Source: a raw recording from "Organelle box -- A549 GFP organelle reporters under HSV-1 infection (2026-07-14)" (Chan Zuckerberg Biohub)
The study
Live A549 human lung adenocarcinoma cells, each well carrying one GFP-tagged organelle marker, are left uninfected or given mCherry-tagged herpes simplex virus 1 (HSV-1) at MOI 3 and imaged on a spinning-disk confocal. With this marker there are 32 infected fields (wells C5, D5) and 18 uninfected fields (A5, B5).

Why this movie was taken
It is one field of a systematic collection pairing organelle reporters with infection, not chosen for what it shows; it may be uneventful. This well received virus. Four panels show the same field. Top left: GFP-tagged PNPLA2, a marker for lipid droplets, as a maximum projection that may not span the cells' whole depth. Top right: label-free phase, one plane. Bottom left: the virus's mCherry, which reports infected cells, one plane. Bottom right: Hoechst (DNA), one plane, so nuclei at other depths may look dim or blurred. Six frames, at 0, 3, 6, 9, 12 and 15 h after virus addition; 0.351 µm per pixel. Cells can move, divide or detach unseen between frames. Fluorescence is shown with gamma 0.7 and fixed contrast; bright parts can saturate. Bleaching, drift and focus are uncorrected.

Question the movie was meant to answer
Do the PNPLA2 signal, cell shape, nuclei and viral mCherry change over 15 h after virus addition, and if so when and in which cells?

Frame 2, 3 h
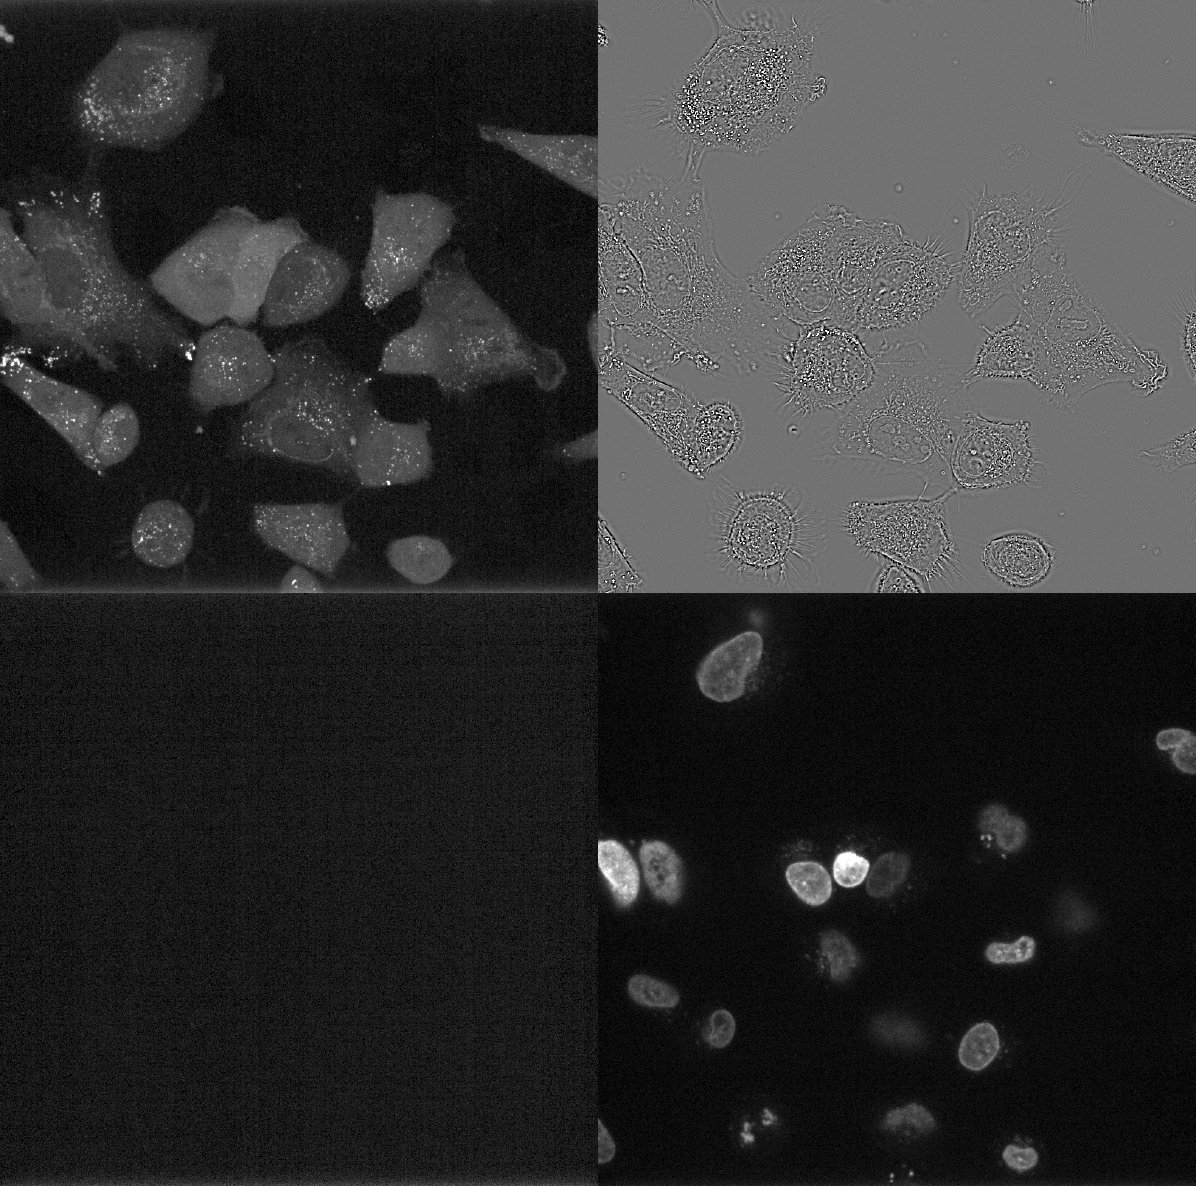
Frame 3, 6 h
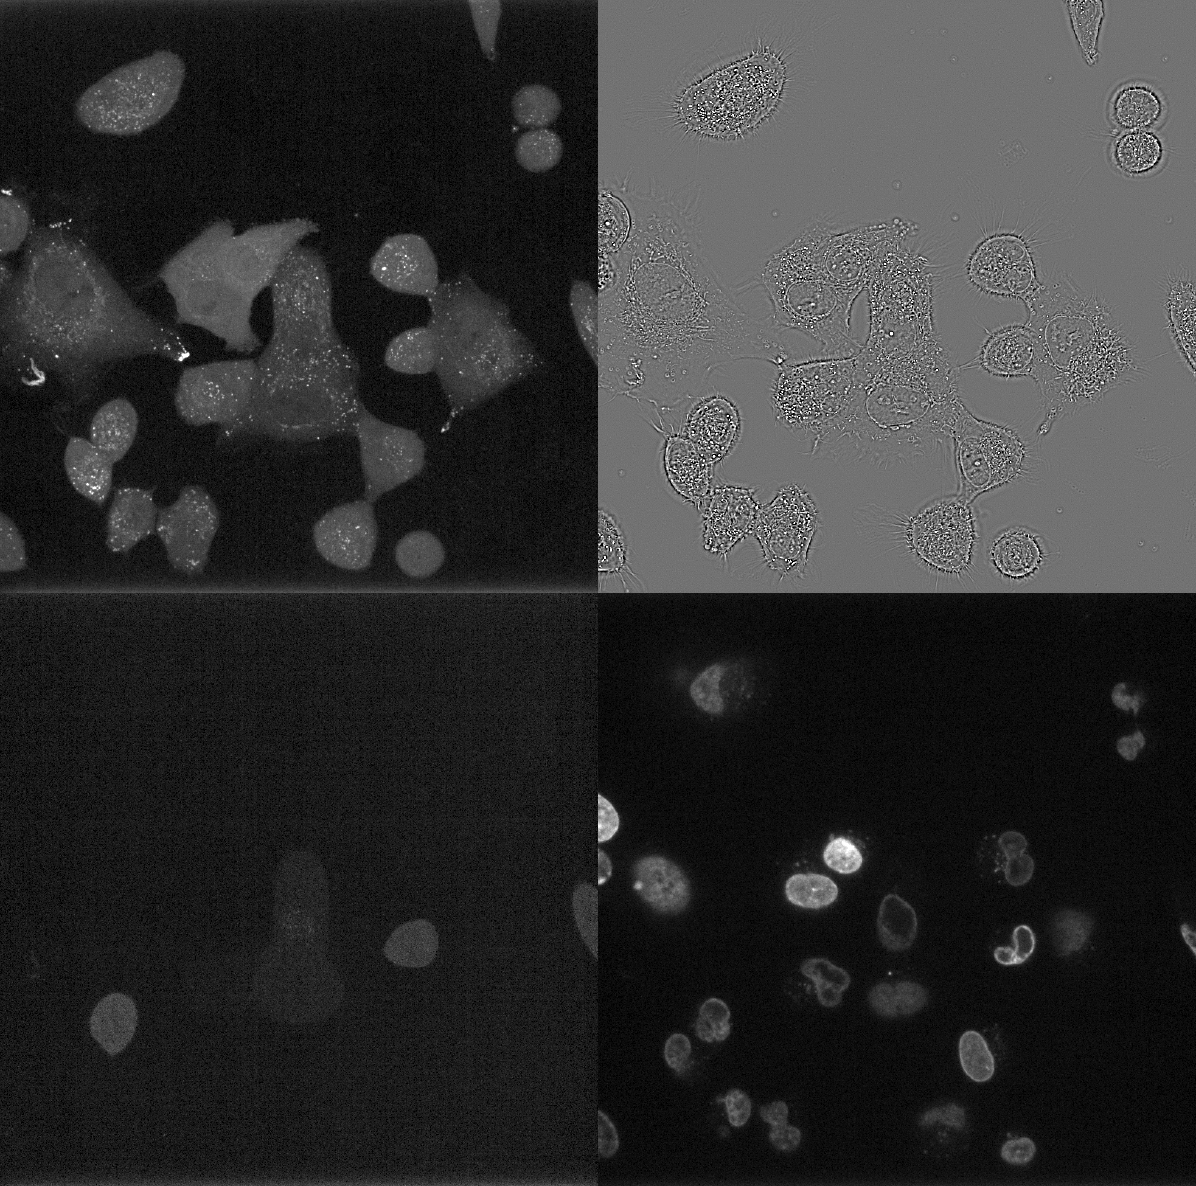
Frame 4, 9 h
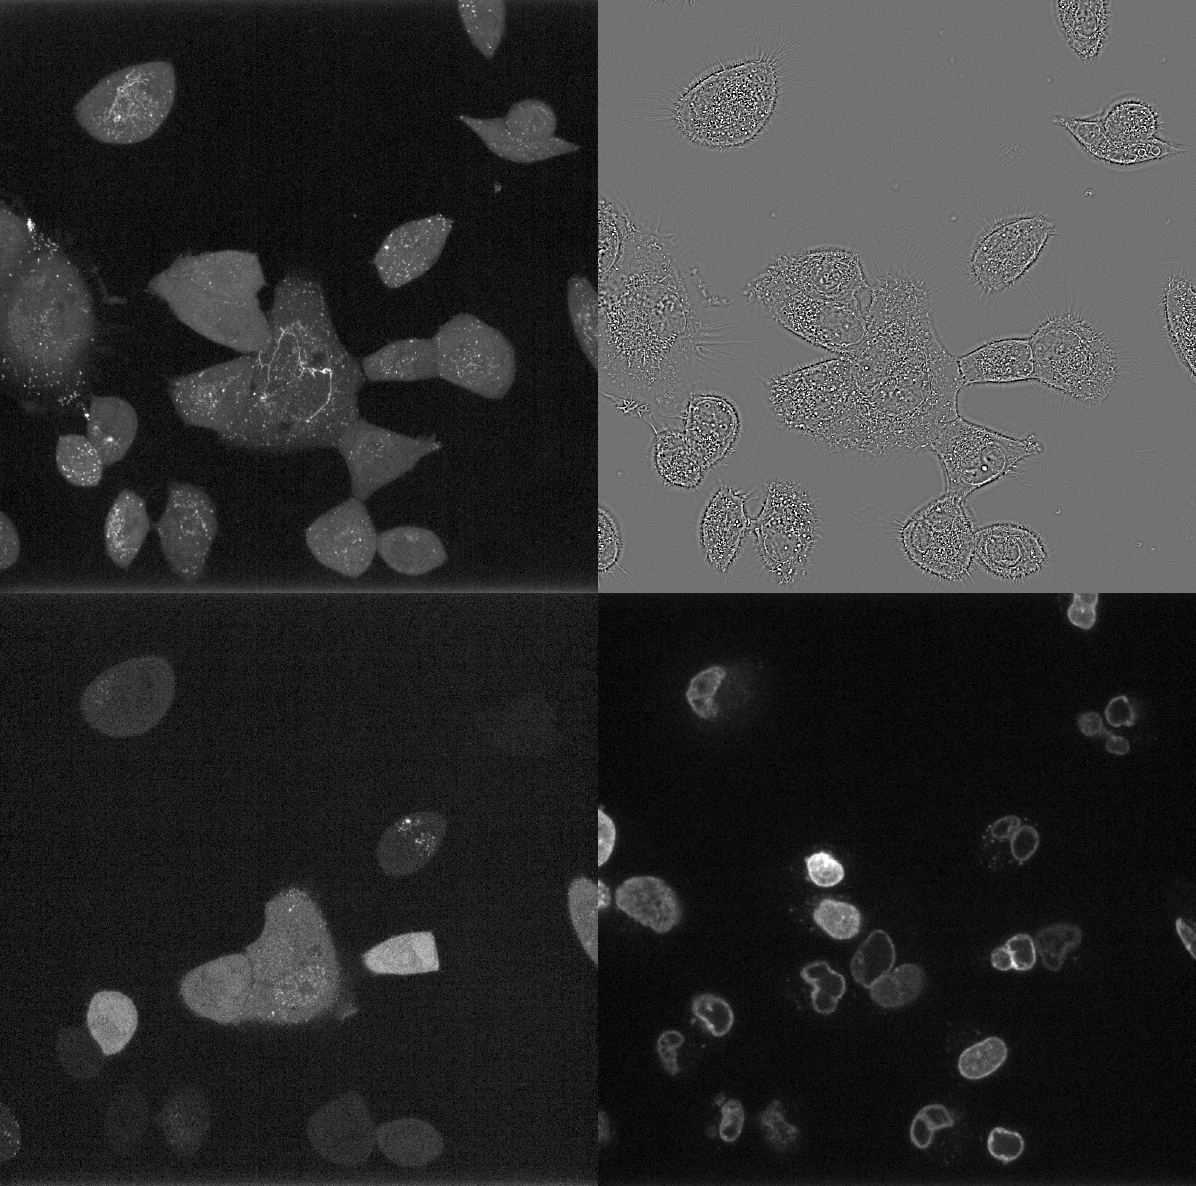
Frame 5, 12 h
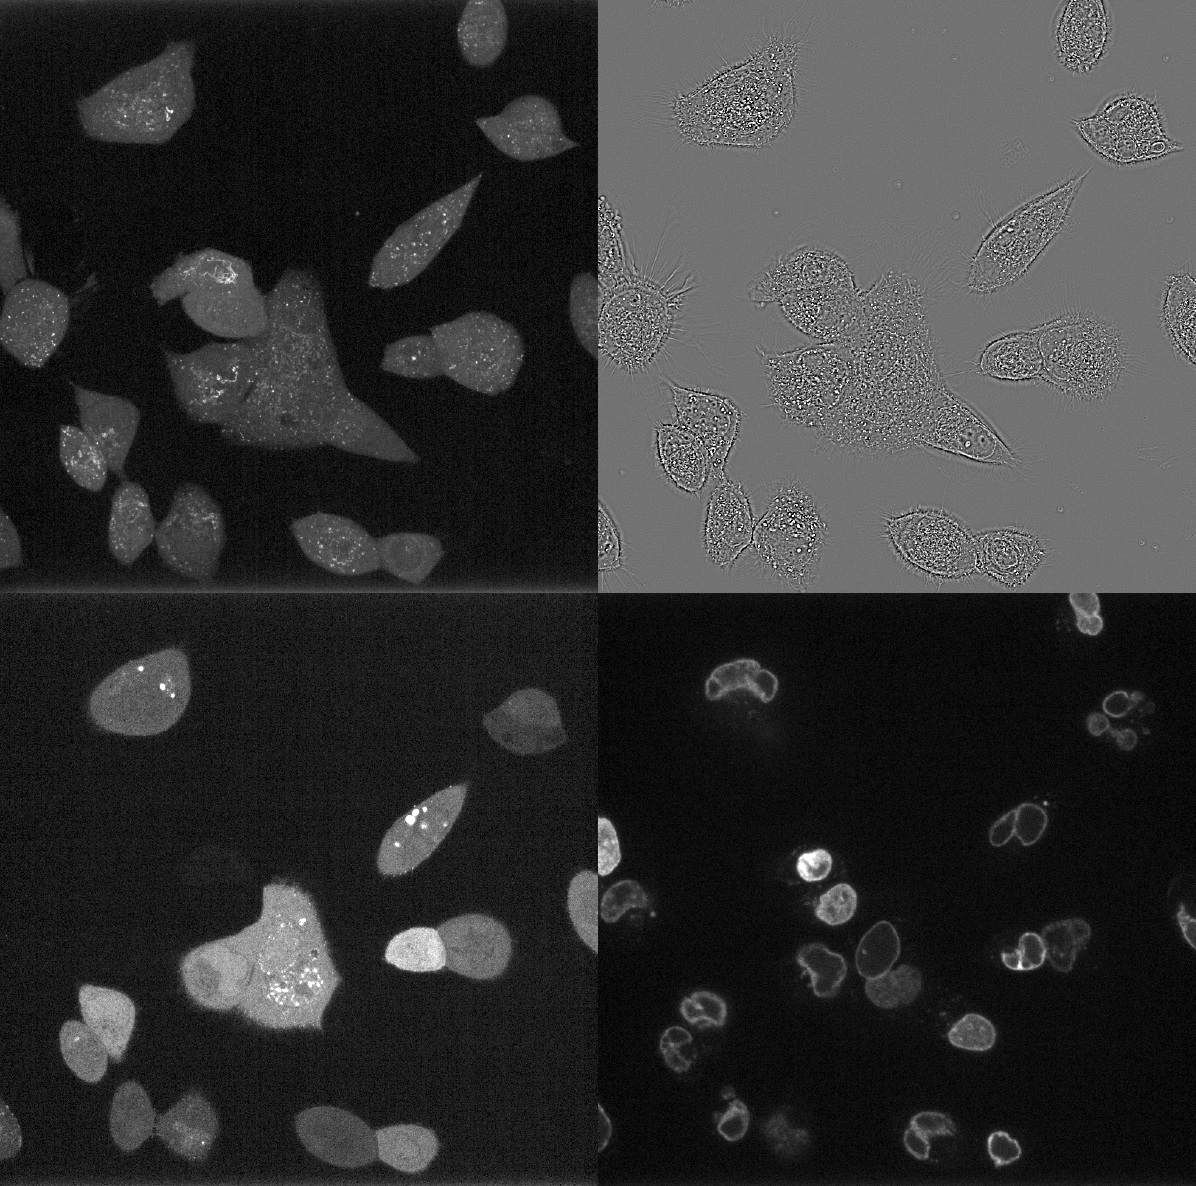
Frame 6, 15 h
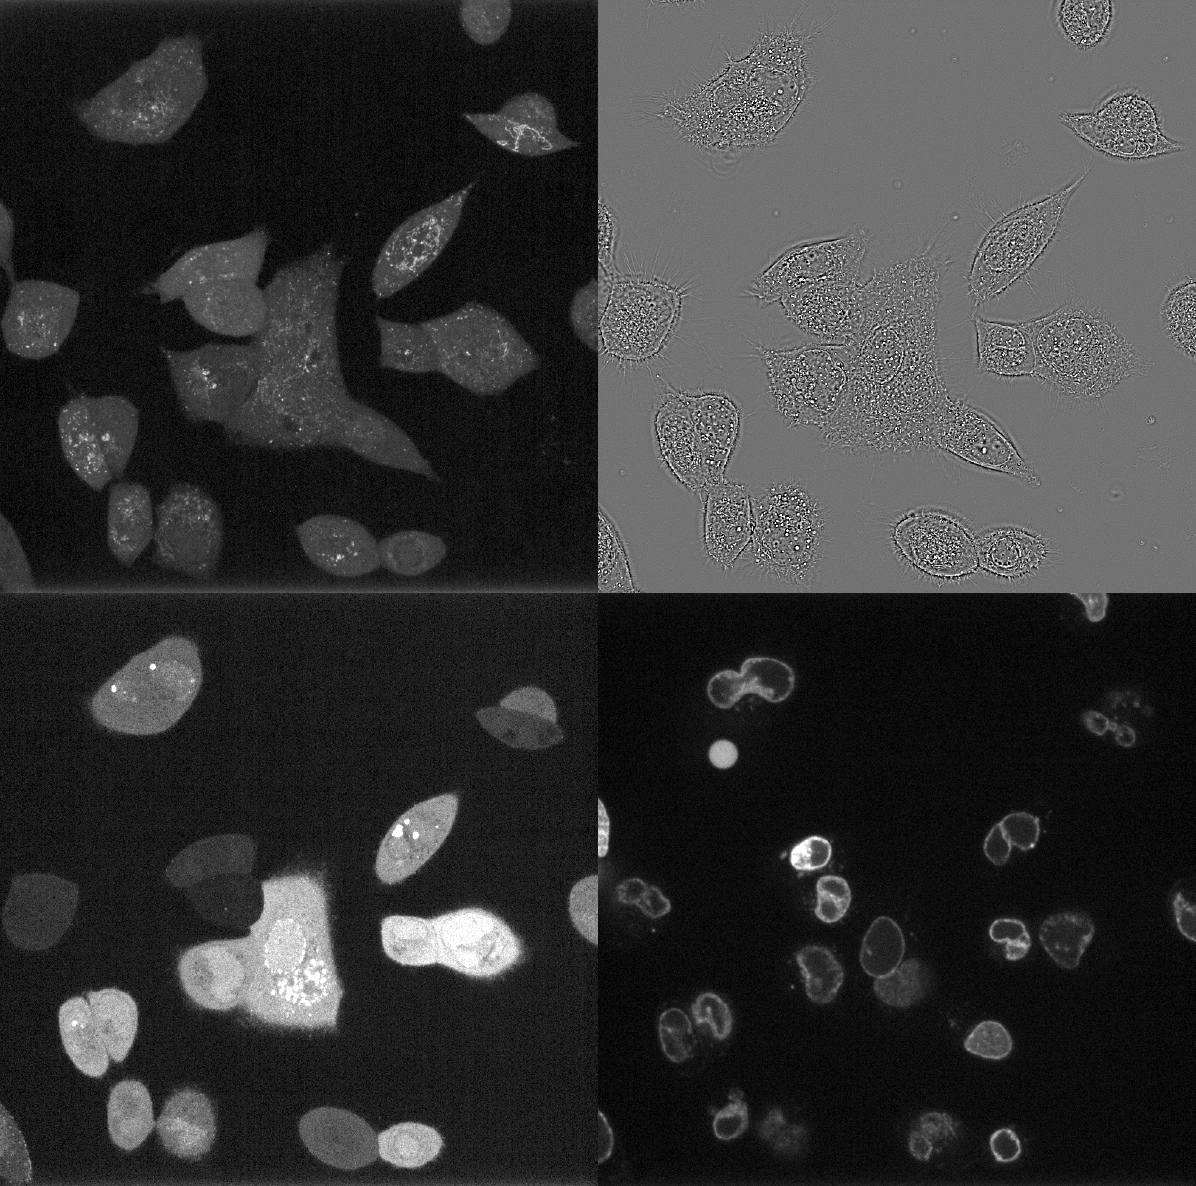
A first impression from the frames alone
PNPLA2 changes from puncta to long threads, loops and nets in different cells at different times, then breaks up again. Frames: PNPLA2 traces branching threads in two cells at 9 h. Both return to puncta or clumps by 12 h, while other cells first show threads at 12 or 15 h. The threads do not follow mCherry level: the brightest cells lack them, and one barely positive cell has loops. The earlier notes found threads in four infected fields and neither of two uninfected ones. Known: PNPLA2 normally sits on round droplets, with an ER or cytosolic pool. Inference: infection may trigger a transient stage in which lipase moves onto ER-like tubules or droplets line up on a filament. Each cell would pass through it on its own clock.

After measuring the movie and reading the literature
Fat-digesting enzyme forms threads in some herpes-infected cells
In 12 cells across three herpes-infected fields, a tagged fat-digesting enzyme that normally looks like scattered dots appeared as threads, loops or nets between 9 and 15 hours, faded within three hours in the three cells examined most closely but not in all, and formed no clear threads in three uninfected fields.

Two needed tests came out against or weak. No automatic line measure separated infected from uninfected cells, and random per-cell crops showed no long threads in either group. The claim therefore rests on visual scoring by one imperfectly blinded reader.

PNPLA2 (ATGL) is a triglyceride lipase that normally marks round lipid droplets. In this infected field it is punctate for 6 h. From 9 h some cells show smooth, branching bright lines, loops and nets up to about 27 µm long: two cells at 9 h, two more at 12 h, two more at 15 h. In 3 of 3 long-thread cells that could be followed here, the conspicuous threads were mostly gone one frame later. That is not universal: cells in the two other infected fields keep loops or short lines from 12 to 15 h.

In all I list 12 thread cells, in 3 of 3 infected fields from two wells, and none in 3 uninfected fields. In shuffled tiles, 15 of 132 infected and 0 of 144 uninfected had definite threads; borderline tiles were 12 and 6. Tiles are not independent; by field, 3/3 versus 0/3 is only p = 0.1. A second shuffled set gave 9 definite cases, all infected at 9 h or later, none in the same fields at 0-6 h.

mCherry in thread cells ran from near background to strong and did not differ from infected cells overall (p = 0.51, n = 12), so the red signal does not obviously time the event. The 12 h pair cell was barely above background then, but positive at 15 h.

Projection matters: GFP is a maximum projection, and rounded cells stack more droplets into each line of sight, so some borderline lines could be made that way. It explains poorly the long branched lines in the flat two-nucleus cell. Three-hour sampling cannot show assembly or break-up, and excerpting cannot be excluded for the 44 unexamined fields.

What the threads are is untested. ATGL binds membranes tightly and gathers at ER exit sites when its delivery is blocked, so early secretory tubules are my leading guess. HSV-1 precedents support two rivals: ICP0 on transient linear structures that disperse into globular bodies (PMC2882321) and elongated, branched mitochondria (PMC9262197). Virus, rounding and general stress are not separated.

No source paper exists, and open-paper searches found no PNPLA2 threads in herpes infection. What is left as new is the lipase in thread form. Organelle co-labels, nocodazole, frames minutes apart, untagged PNPLA2 staining and a GFP-only control would decide.

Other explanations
1. PNPLA2 or droplets on transient microtubule (or vimentin) bundles, about 25%. For: in HSV-1-infected Vero cells GFP-ICP0 gathers transiently in linear cytoplasmic structures, and microtubules disperse into globular bodies (PMC2882321), a similar thread-then-clump order. Against: lines branch and are few per cell; no tubulin label.
2. Elongated, branched mitochondria, about 15%. For: HSV-1 elongates and branches mitochondria (PMC9262197); the spindle-cell net could be this, and a dim uninfected cell also has a reticular pattern. Against: mitochondrial change lasts into late infection; PNPLA2 is not a usual mitochondrial marker.
3. Virus-associated endocytic or post-Golgi tubules, about 10%; the relevant paper could not be opened.
4. Crowded droplets exaggerated by projection and cell rounding, about 15%. For: rounded cells put more depth behind each pixel and automatic tools confuse crowds with lines. Against: smooth branched lines in the flat two-nucleus cell; many rounded infected cells without threads; no definite thread in droplet-rich uninfected cells.
5. Tag aggregation or general stress instead of HSV-1: overlaps all the above and is untested.

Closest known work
Nearest opened: PMC2882321 (passages): HSV-1 ICP0 gathers transiently in linear cytoplasmic structures and microtubules disperse into globular bodies. Same: virus and thread-then-clump order. Left as new: the lipase PNPLA2 in threads.
PMC9262197 (passages): in HSV-1 cells droplets transiently enlarge and mitochondria elongate and branch. Same: virus, transient droplet change, branched networks. Differs: no PNPLA2 and no thread-like droplets in the passages read.
PMC3138737 (passages): ATGL binds GBF1 and gathers at ER exit sites if delivery is blocked. Same: protein and a non-droplet membrane pool. Differs: no virus, no long threads.
PMC8280141 (passages): early droplet induction after HSV-1 in astrocytes; droplet counts only.
PMC11406995 (passages): Rab6 vesicles in HSV-1 egress; no PNPLA2.
PMC3492727: tried, not available; known only from its title as endocytic tubules used for HSV envelopment.
PMC11045090 and PMC11721518: abstracts only; mitochondrial remodelling in HSV-1, and DFCP1 regulating ATGL on droplets.

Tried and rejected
Automatic ridge length, line filter and skeleton intensity variation: no separation of infected from uninfected. Random nucleus-centred crops: no separation. Bleed-through from mCherry: not supported. Threads only in low-mCherry cells: not supported, p = 0.51, n = 12. Saturation as the cause: unlikely, GFP p99 in the measured thread boxes at their thread frame 172-194 of 255. Repeated frames: cells change between all frames. Claim that all threads vanish in 3 h: withdrawn, since some C5_0 and C5_5 cells keep lines.

